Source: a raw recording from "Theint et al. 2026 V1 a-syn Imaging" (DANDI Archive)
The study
Lewy body dementias involve alpha-synuclein aggregates in cortical neurons and impaired visual perception. The authors inject mouse primary visual cortex (V1) with alpha-synuclein pre-formed fibrils, which seed aggregates, or a control solution, and image spontaneous and visually evoked activity over the following months.

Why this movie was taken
It is one of many recordings, not chosen for what it shows. Awake, head-fixed Thy1-jRGECO1a mouse 341, 3 months after injection; the file does not say fibrils or control. Two-photon imaging of upper-layer V1 through a cranial window. jRGECO1a, a red calcium indicator, brightens when neurons and their processes fire; it does not report aggregates. Left: fluorescence, fixed contrast. Right: same field, dF/F above each pixel's 30th percentile, 0% black to +80% white, smoothed; faint flickering grain is photon noise. Pixels 1.1 µm. The clip covers 0 to 59.6 s in 150 frames, each averaging 4 raw frames taken at 10 per second (0.4 s per frame), so brief events are blurred. Frames were rigidly aligned and edges trimmed; motion in depth remains and bleaching is uncorrected. By protocol, gratings in one of 8 directions were shown to the opposite eye for 1 s, with 3 s of gray between; onsets and directions are not in the file.

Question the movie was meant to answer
Which cells or processes in this field change in calcium signal during grating viewing, when, and how strongly?

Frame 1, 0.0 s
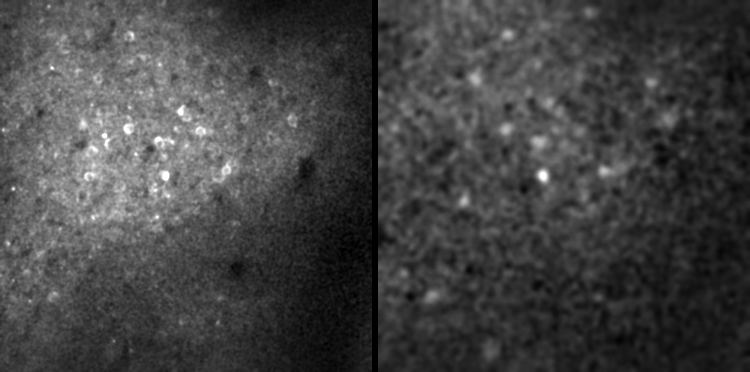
Layer 2/3 or nearby upper-layer pyramidal neurons of V1 probably make up most of the labelled cells, since Thy1 lines favour excitatory neurons. Many somata appear as rings because jRGECO1a is largely kept out of the nucleus; dendrites and axons too fine to resolve form the surrounding haze, and the larger dark gaps are probably blood vessels. When a neuron spikes, voltage-gated channels admit calcium, the indicator brightens within a fraction of a second, and pumps and buffers then clear the calcium. In Thy1-jRGECO1a mice the signal halves within about 0.11 to 0.18 s after a grating response [PMC6181368], so a transient can largely vanish between two frames here. In mouse V1, many such neurons prefer a particular grating orientation or direction, so each 1 s stimulus should recruit a sparse subset. The study asks whether seeded alpha-synuclein aggregates alter this activity, but this mouse's treatment is unknown and aggregates are not visible here.

One compact soma in the central cluster is far above its own baseline, consistent with a recent burst of spikes; it is also bright and filled in the raw fluorescence. Several other somata, including one beside the paired rings at the cluster's edge, are modestly raised. They stand on a diffuse rise that averages nearly 20% across the field and is strongest where labelled cells are dense, as shared neuropil activity could produce, although cell-poor tissue is raised too. Without onset times, a single frame cannot separate grating responses from spontaneous firing.

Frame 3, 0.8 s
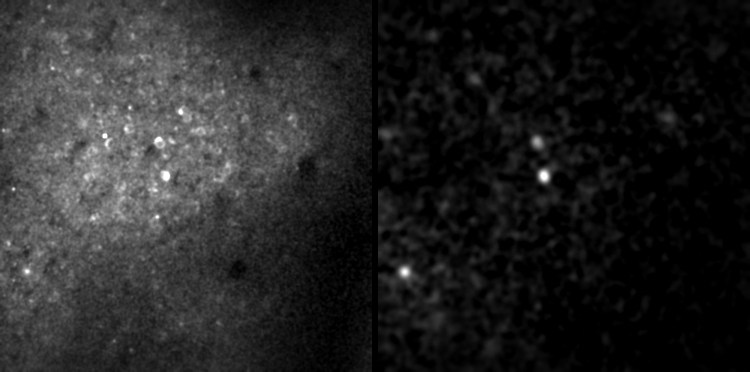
Activity narrows to a few neurons that fire at different moments. One ring-shaped soma just above the compact bright cell rises sharply by 0.4 s and partly falls by 0.8 s, as expected when a short burst admits calcium that is then cleared. The compact soma dips slightly and then rises to its highest level at 0.8 s, suggesting renewed spiking. A small structure near the field's edge, either a soma or a thick process, switches on by 0.4 s and strengthens by 0.8 s. This staggering argues against one synchronous event; whether a grating drove any of them remains unknown.

Meanwhile the surrounding neuropil, and most somata that were modestly raised, fall toward baseline. Calcium clearing after shared activity explains part of this. Dim, cell-poor tissue falls too, by a similar absolute amount even inside vessels, so part of the first frame's rise was probably added light rather than calcium. The fine structure of silent tissue holds steady, so a depth shift is not needed to explain the drop.

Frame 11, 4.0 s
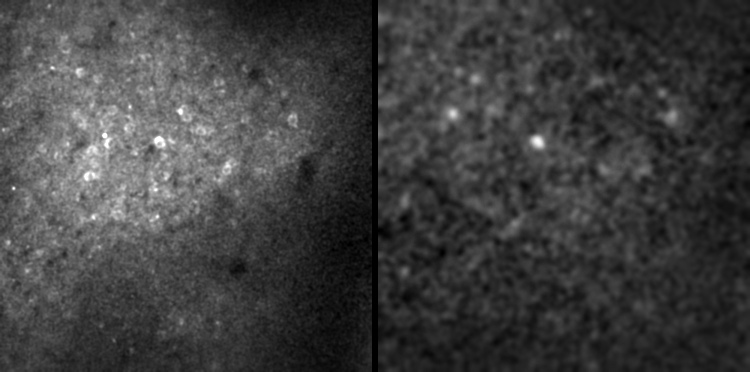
A larger group of neurons becomes active together, then quiets. The compact soma, its ring-shaped neighbour and the edge structure all lose most of their signal by 1.2 s, a pace that ordinary jRGECO1a clearance allows once spiking stops. By 2.0 s two other somata rise; one of them strengthens sharply at 2.4 s, probably from repeated spiking. At 2.8 s about ten somata, including the compact one, are raised together, with diffuse neuropil signal around the upper-left group. Shared visual input or a spontaneous network event could recruit them; a grating response is plausible but needs repeats at the 4 s cycle. Most are near baseline by 3.6 s.

At 4.0 s the ring-shaped soma is strong again, about 45% above its local baseline, and another soma is raised. The whole field brightens with them by a similar absolute amount in vessel interiors, the unlabelled corner and dim tissue. Calcium cannot do that in a vessel lumen, so this is probably stray light reaching the detector, perhaps from the stimulus screen. It would add only about 4% to a bright soma, so the ring-shaped neuron's response is real.

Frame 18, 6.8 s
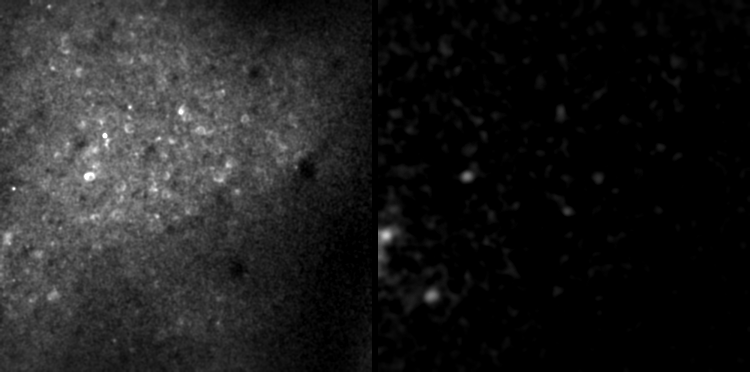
A much larger group of neurons fires together, then the signal fades cell by cell. The ring-shaped soma stays raised through 4.4 s and falls by 4.8 s, as one of two touching somata at the cluster's edge rises. A cluster soma and an upper-left soma reach the ceiling by 5.2 s. By 5.6 s both of the touching pair, that cluster soma and two cells in the sparser tissue are near or above it, consistent with bursts. By 6.0 s one of the pair has dimmed and another cluster soma has joined, so recruitment is staggered, with fifteen to twenty sites active. Neuropil rises too, most where labelled cells are dense, as local axons and dendrites would if many were active. The group peaks 1.6 to 2 s after the field-wide light rise at 4.0 s. If that light marks a grating, most of these cells fired after the 1 s stimulus rather than with the ring-shaped neuron.

Two somata then fade gradually through 6.8 s, more slowly than jRGECO1a clears alone, so their spiking probably tapers rather than stops. From 6.4 s the neuropil falls to baseline as the shared event ends. A structure at the field's edge switches on by 6.8 s against that fall, so it is probably firing separately.

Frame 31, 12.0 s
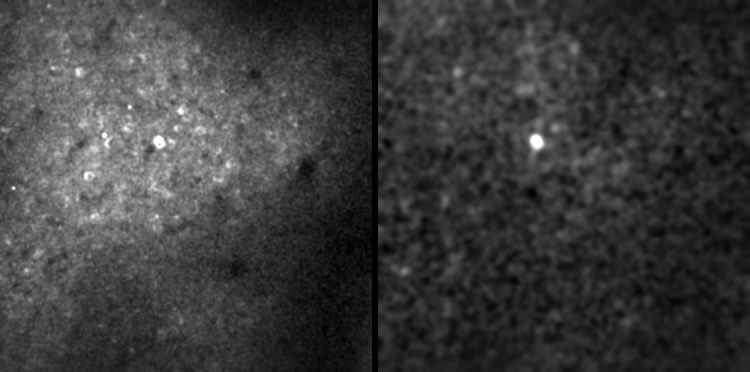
One neuron now shows the repeating pattern expected of a grating response. The ring-shaped soma surges to the display ceiling by 8.0 to 8.4 s, falls to a modest signal at 9.6 s and near baseline by 10.8 s, then surges again at 12.0 s. With its signals near 0.4 and 4.0 s, that makes four, roughly 4 s apart. The uniform light seen at 4.0 s also returns at 8.0 and 12.0 s, in vessel interiors as well as tissue. That interval matches the stimulus protocol, and a black-screen recording of the same field lacks it, so the light is probably leaking from the stimulus screen and the neuron is probably grating-driven. Responding on every cycle suggests broad direction tuning, although stimulus-locked movement or arousal remains possible.

Other neurons keep different times. A soma in the sparser tissue finishes fading by about 8 s. Several scattered somata are modestly raised at 9.6 s over a dark background, which favours cell-specific calcium. One of the touching pair nears the display ceiling at 10.8 s, and a lower-left cluster soma reaches it at 11.2 s; both are near baseline by 12.0 s.

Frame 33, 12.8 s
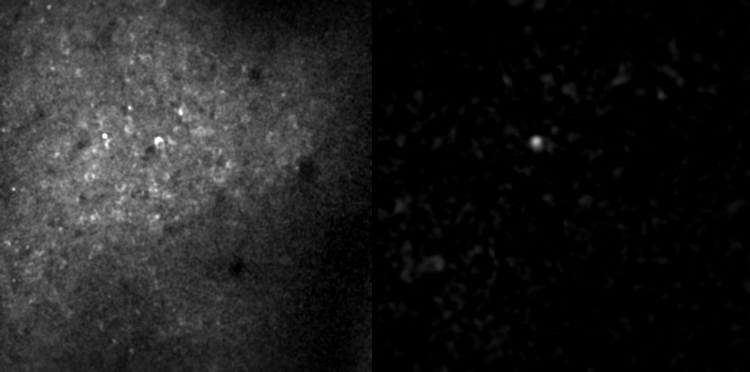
The ring-shaped neuron is probably passing from its burst into calcium clearance. Its soma stays at the display ceiling through 12.4 s, about 66% above its local baseline, then falls to roughly 47% at 12.8 s while nearly everything around it is at or below baseline. Because jRGECO1a normally loses most of its signal within 0.4 s once spiking stops, this slow fall suggests that the neuron is still firing at a declining rate. The surrounding loss comes as the screen's stray light ends and neuropil quiets, while silent tissue keeps its structure. This is the tail of the same surge, so it adds no new cycle to the roughly 4 s rhythm.

A second soma just below it rises at 12.4 s, against falling neuropil, and is gone by 12.8 s. A few spikes could explain both the rise and the quick loss. I would not count it as a grating response without a repeat.

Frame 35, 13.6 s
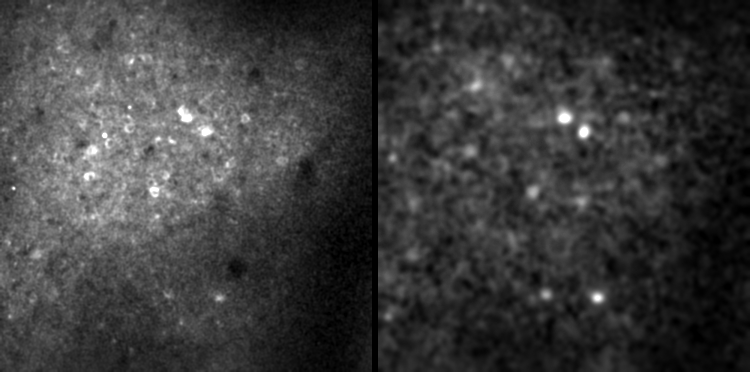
A small group of neurons switches on within one 0.4 s frame, probably by firing bursts. At 13.6 s two neighbouring somata at the central cluster's edge reach the display ceiling, and one of two raised cells in the sparser tissue is nearly as strong. Other cluster somata rise modestly. That sparse-tissue cell also fired at 5.6 s, two 4 s cycles earlier, as did a cell very close to one of the edge pair. Grating drive with direction selectivity could explain a response that skips cycles, but one apparent repeat cannot exclude spontaneous firing.

The group follows the ring-shaped neuron's last surge, and the accompanying screen light, by about 1.6 s, so these cells may respond after the grating ends. The ring-shaped neuron is near baseline by 13.6 s. An upper-left soma is strong only at 13.2 s, a brief burst that jRGECO1a can clear within a frame. Diffuse signal also rises at 13.6 s, in proportion to how densely tissue is labelled and without added screen light, so shared neuropil activity probably contributes.

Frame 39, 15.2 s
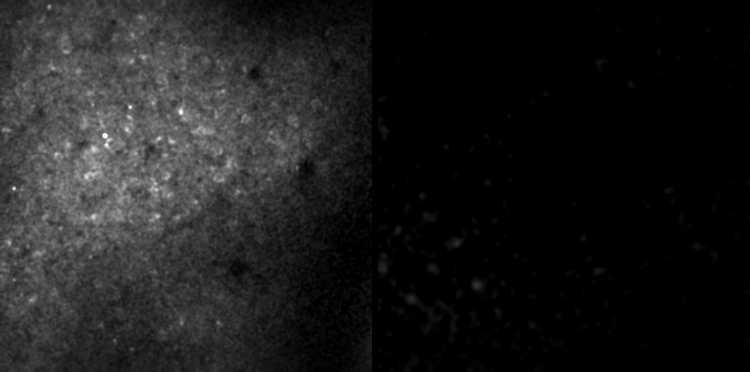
The small group that burst at 13.6 s now quiets cell by cell, as expected when spiking stops and pumps and buffers clear calcium. Of the two somata at the cluster's edge, one falls to about half its signal by 14.0 s while the other keeps about three quarters and is still visible at 14.4 s; neither stands out by 14.8 s. The two cells in the sparser tissue weaken together and are lost by 14.4 s. Since the indicator clears quickly, the more persistent soma probably went on firing after its neighbour stopped. One distant ring-shaped soma is faintly raised at 14.0 and 14.4 s, too weakly to call a response.

By 15.2 s nearly all cells and neuropil read at or below baseline. Silent tissue keeps its fine structure, so this is better read as a lull in shared activity than as an abrupt change of focus, although weak firing could be missed. No strong new burst appears after 14.0 s in this interval.

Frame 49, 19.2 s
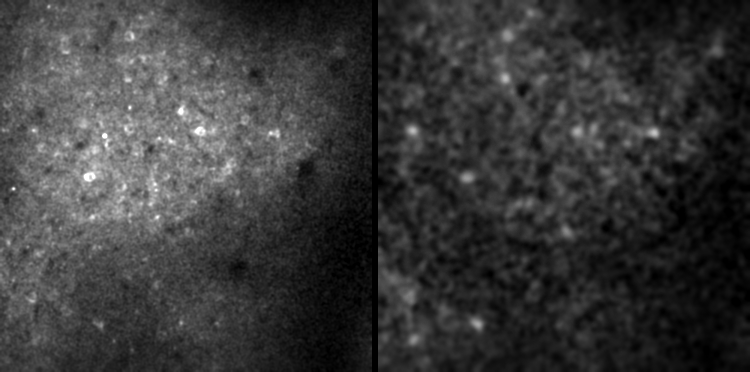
Two neurons fire strongly in turn, which suggests separate sparse responses rather than one network-wide burst. The ring-shaped soma in the central cluster rises at 16.0 s, as the screen's stray light returns, and nears the display ceiling at 16.4 s, on a fifth cycle of its rhythm. It declines to a smaller signal at 16.8 s and is nearly lost by 17.2 s. That course fits a burst followed by calcium clearance, while the surrounding neuropil also quiets. A structure in the sparse lower tissue is raised only at 16.8 s.

A soma left of the ring-shaped neuron, and deeper in the cluster, bursts by 18.0 s. It falls to a moderate signal at 18.4 s and is still raised at 19.2 s. It stays bright as the surrounding signal drops and then returns, which supports a real transient. Several other somata and an edge structure are raised at 18.0 s over dark neuropil, but most fade by 18.4 s. At 19.2 s many modest somata rise with the neuropil, mainly where labelling is dense, as a shared network event would produce, so individual cells are hard to separate from it.

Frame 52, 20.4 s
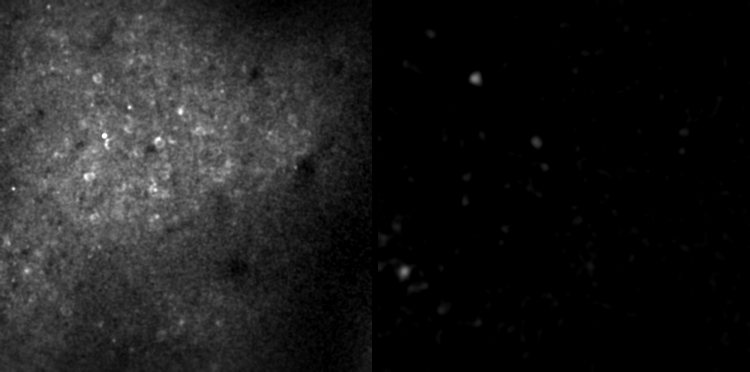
The ring-shaped neuron in the central cluster fires on a sixth cycle. It nears the display ceiling at 20.0 s, about 4 s after its last onset, and is dimmer but still raised at 20.4 s, consistent with a burst followed by calcium clearance. An upper-left soma rises with it and keeps more of its signal, as does the structure near the field's edge that switched on at 0.4 s. Their unequal decline suggests cell-specific calcium, because a shared loss of light should dim them similarly. Their shared timing suggests that the same stimulus reaches all three.

The field-wide brightening at 20.0 s is largely the uniform light that accompanies each cycle, and its end accounts for much of the drop at 20.4 s; neuropil quiets too. Silent tissue shows no stimulus-locked change in structure, so refocusing is a poor explanation for the rhythm. A separate set in the sparser lower tissue builds from 18.8 s and peaks near 19.6 s, and a soma below the cluster follows the same course. Because they start before this cycle's light, a grating probably did not trigger them.

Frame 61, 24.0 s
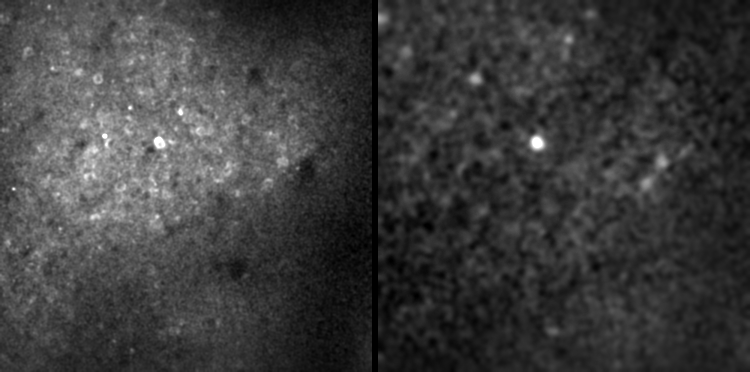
The ring-shaped neuron in the central cluster fires again, on a seventh cycle of its 4 s rhythm. It is near baseline from 20.8 s, when its soma barely stands out from its surroundings. It is at the display ceiling at 24.0 s, far above the uniform screen light that arrives in the same frame. The upper-left soma that rose with it at 20.0 s is modestly raised again, so it probably shares the drive.

Between these surges, a soma at the cluster's lower-left edge bursts by 22.4 s, and a cell in the sparser tissue below strengthens sharply at 22.8 s. A neighbour of the upper-left soma is briefly strong at 22.0 s. The first two remain raised at 23.2 s while neuropil falls to baseline, which supports real calcium transients. Their steep drop is no faster than jRGECO1a clearance. This resembles the groups at 5.6 and 13.6 s but comes 2.4 to 2.8 s after the last light pulse rather than 1.6 s, so a fixed stimulus phase is uncertain.

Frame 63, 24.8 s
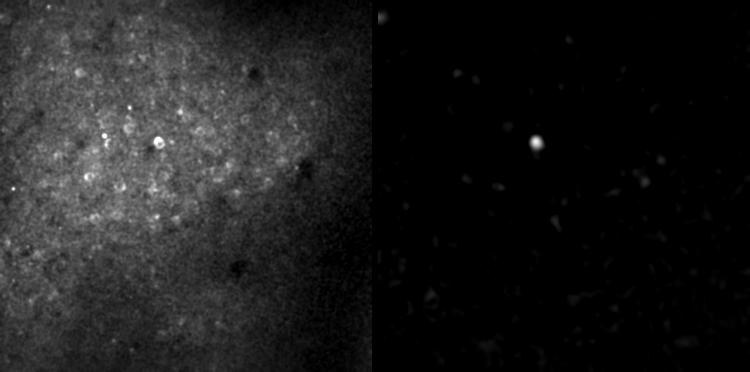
The ring-shaped neuron is probably in the sustained part of its seventh burst. It stays at the display ceiling through 24.4 s. At 24.8 s it is only slightly dimmer, its ring still clear, while almost all other cells and neuropil fall to baseline as the screen light ends. Because jRGECO1a clears most of its signal within 0.4 s of the last spikes, holding about 60% above local baseline for three frames implies continued firing for roughly the length of a grating.

Two neighbouring somata beside a vessel at the cluster's edge join briefly. Both are modestly raised at 24.0 s; one reaches the ceiling at 24.4 s, suggesting a burst, and the other rises less. Both are nearly gone by 24.8 s, which a short burst and normal clearance can explain. The upper-left soma fades over the same frames.

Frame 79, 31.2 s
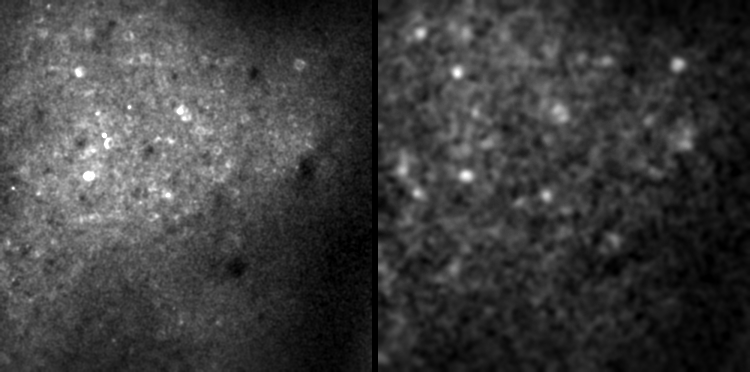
Different neurons take turns, then a wider group becomes active together. After the ring-shaped neuron's surge, two somata near the vessel at the cluster's edge are near the display ceiling by 26.0 s, consistent with bursts; the lower is one of the pair raised at 24.4 s. By 26.8 s the upper keeps a small signal while the lower is lost. At 28.0 s the ring-shaped neuron rises again with the screen light, 4 s after its last surge, and reaches about 48% above its local baseline at 28.4 s. This eighth response is weaker than the seventh, so its strength is not fixed, as varying grating direction or variable spiking could produce. A soma to its left and the edge structure rise with it.

By 31.2 s about a dozen somata are raised; the upper-left soma that flashed at 22.0 s and a lower-left cluster soma are strongest and look filled in the raw fluorescence, as expected from bursts. Neuropil brightens in proportion to labelling, with no added screen light, so this is probably a shared neural activation, although silent structure also shifts slightly. It precedes the next expected pulse by about 0.8 s. The ring-shaped neuron takes no visible part.

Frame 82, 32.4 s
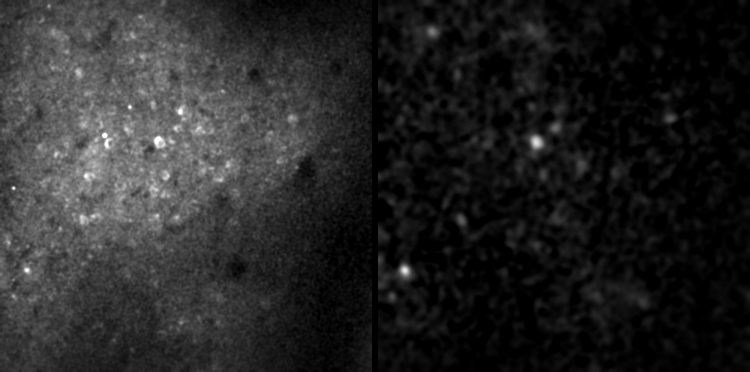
The ring-shaped neuron in the central cluster fires on a ninth cycle. It is at baseline at 31.6 s, raised at 32.0 s, 4 s after its onset at 28.0 s, and stronger at 32.4 s, about 52% above its local baseline. The further rise comes while neuropil falls to baseline, so it reflects added spiking. The edge structure in the sparser lower-left tissue strengthens over the same frames, as it did at 20.0 and 28.0 s, so the two are probably recruited by the same stimulus.

The wider group seen at 31.2 s breaks up first: its two strongest somata fall to modest signals by 31.6 s. As they fall, another soma at the cluster's lower edge reaches the display ceiling, consistent with a burst, then fades over two frames. A distant ring-shaped soma stays raised at 31.6 s and is lost by 32.0 s, as a burst ending between those frames could explain.

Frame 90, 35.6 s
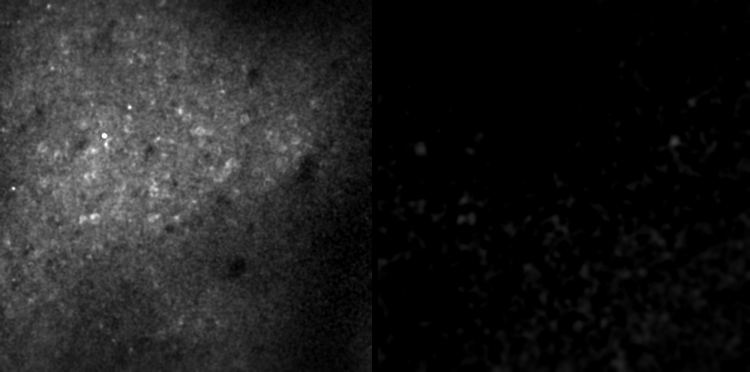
The ring-shaped neuron's ninth surge ends and a different set of neurons takes over. By 32.8 s its soma falls to a smaller signal with the ring still visible, consistent with calcium clearance, and the edge structure dims with it. By 33.6 s both are near baseline, when about five somata are raised instead, including an upper-left cell, a lower-left cluster cell and a ring touching a persistently bright spot in the cluster. Neuropil rises around the upper group while the lower field stays dark, so the activation looks partly local.

Recruitment is staggered: at 34.0 s the upper-left cell has faded, a touching pair persists, and a soma at the cluster's upper edge reaches the display ceiling, probably from a burst. That soma was one of the two strongest at 13.6 s. Both times it followed the ring-shaped neuron's onset by about 1.6 to 2 s, which hints at a delayed or offset response, though most of its partners differ.

Nearly all of these cells fall by 34.4 s, the strongest to about a third. This is within normal jRGECO1a clearance, so the bursts were short. By 35.2 and 35.6 s most tissue reads at or below baseline, a quiet spell before the next cycle.

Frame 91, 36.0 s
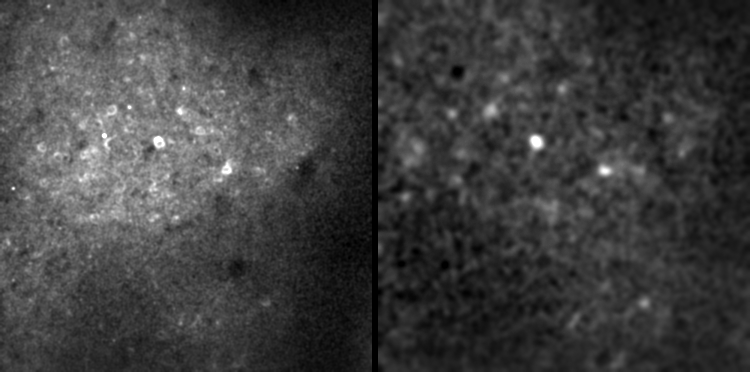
The ring-shaped neuron in the central cluster fires on a tenth cycle. Its soma goes from no visible signal at 35.6 s to the display ceiling at 36.0 s, 4 s after its ninth surge began. A soma toward the cluster's edge rises almost as strongly. It is one of the touching pair that burst near 5 s, so it is recruited far less often than the ring-shaped neuron, as direction tuning could produce. An upper-left soma and a few others are only modestly raised, while another upper-left cell stays below its baseline.

The whole field brightens in the same frame, in vessel interiors as much as in tissue, as it has on every cycle. This is probably screen light marking a grating, and it is too small to create the two strong responses, adding only about 4% to a soma as bright as the ring-shaped neuron. The neuron therefore starts firing within 0.4 s of a stimulus marker. Movement or arousal evoked by the grating could still contribute to that drive.

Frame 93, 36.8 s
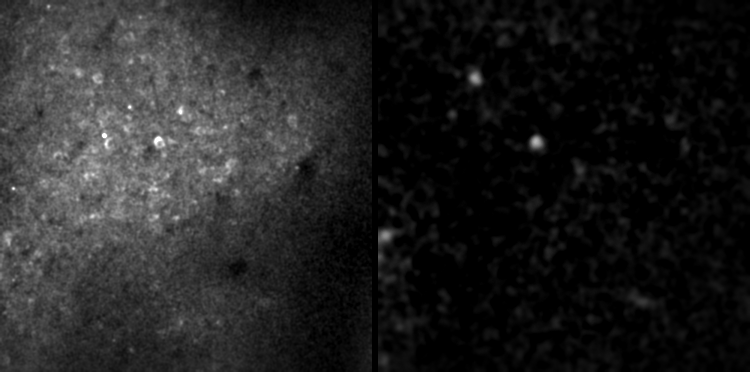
The ring-shaped neuron in the central cluster sustains its tenth burst, then begins to clear calcium. Its soma stays at the display ceiling through 36.4 s, about 69% above its local baseline, and is still clearly raised, near 52%, at 36.8 s, when most cells and neuropil have fallen to baseline or below. That slow fall outlasts the screen light and suggests firing through much of the grating.

The soma from the touching pair follows a different course: it drops to a modest signal by 36.4 s and is lost by 36.8 s, as expected if it fired only a short burst at stimulus onset.

An upper-left soma rises modestly at 36.4 s and further at 36.8 s against the falling background, which favours late spiking. Its neighbour, below baseline at 36.0 s, only returns to baseline. A structure at the field's lower-left edge, the same one that switched on at 6.8 s, is raised only at 36.8 s, again as surrounding signal falls.

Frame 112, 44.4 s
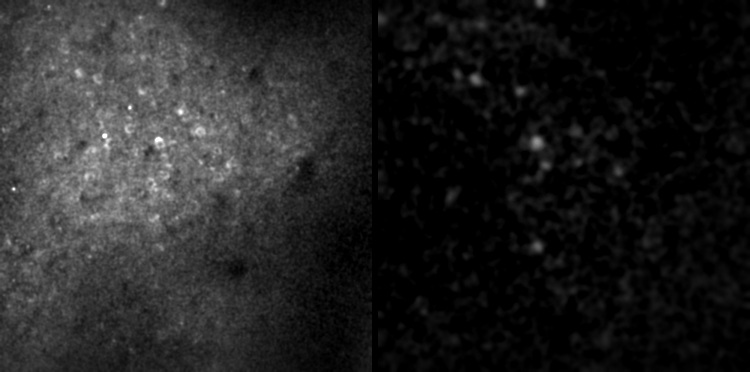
The ring-shaped neuron completes an eleventh cycle and starts a twelfth. Its surge is gone by 38.0 s; the soma is at the display ceiling at 40.0 and 40.4 s, still strong at 40.8 s, near baseline by 42.4 s, and moderately raised from 44.0 s as the next light pulse arrives. At 40.8 s a soma to its left is as bright, and structures in the sparser lower tissue rise modestly with them.

At 41.2 s, as the ring-shaped neuron dims, another group bursts together: a soma just below it, a sparse-tissue cell and the soma at the cluster's upper edge. The last two were also among the strongest at 13.6 s. Their return 1.2 to 1.6 s after a pulse makes a delayed or offset response more plausible.

Two neighbouring upper-left somata also fire. Both are raised at 38.8 s and again at 42.4 s; one is also raised at 43.2 s and the other at 40.0 and 44.0 s, the latter in phase with the ring-shaped neuron. They therefore overlap rather than strictly alternate. Different partners join them, a cluster soma at 39.2 s and a lower-edge soma at 43.2 s, as varying grating direction could produce.

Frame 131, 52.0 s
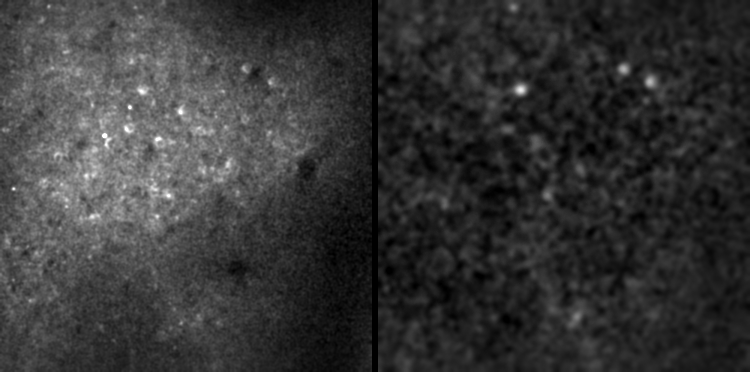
A second neuron now joins the 4 s rhythm more clearly. A soma above and left of the ring-shaped neuron is weakly raised at 40.0 s, outlasts the next pulse from 44.0 to 45.6 s, and is strong at 48.0 and 48.4 s and strongest at 52.0 s. A weak signal at 49.6 s is too late to be residual calcium, so it probably fired again. The spacing suggests stimulus input shared with the ring-shaped neuron.

The ring-shaped neuron is lost by 45.6 s, moderately raised at 48.0 s (a thirteenth cycle) and only slightly raised at 52.0 s. Since it often peaks one frame after the light pulse, 52.0 s probably catches only its onset.

Two somata flanking an upper vessel also fire at 52.0 s. One begins by 51.2 s, before the pulse, so the stimulus did not start it. Other bursts fall between pulses: one soma at 45.2 s, another at 46.8 s, and at 49.2 s a lower-edge soma that also fired at 31.6 s. Tissue is near baseline at 49.6 and 50.8 s; the field-wide rise at 52.0 s is again largely uniform light. Near 47 s silent structure does shift slightly, so small depth motion may affect weak signals there.

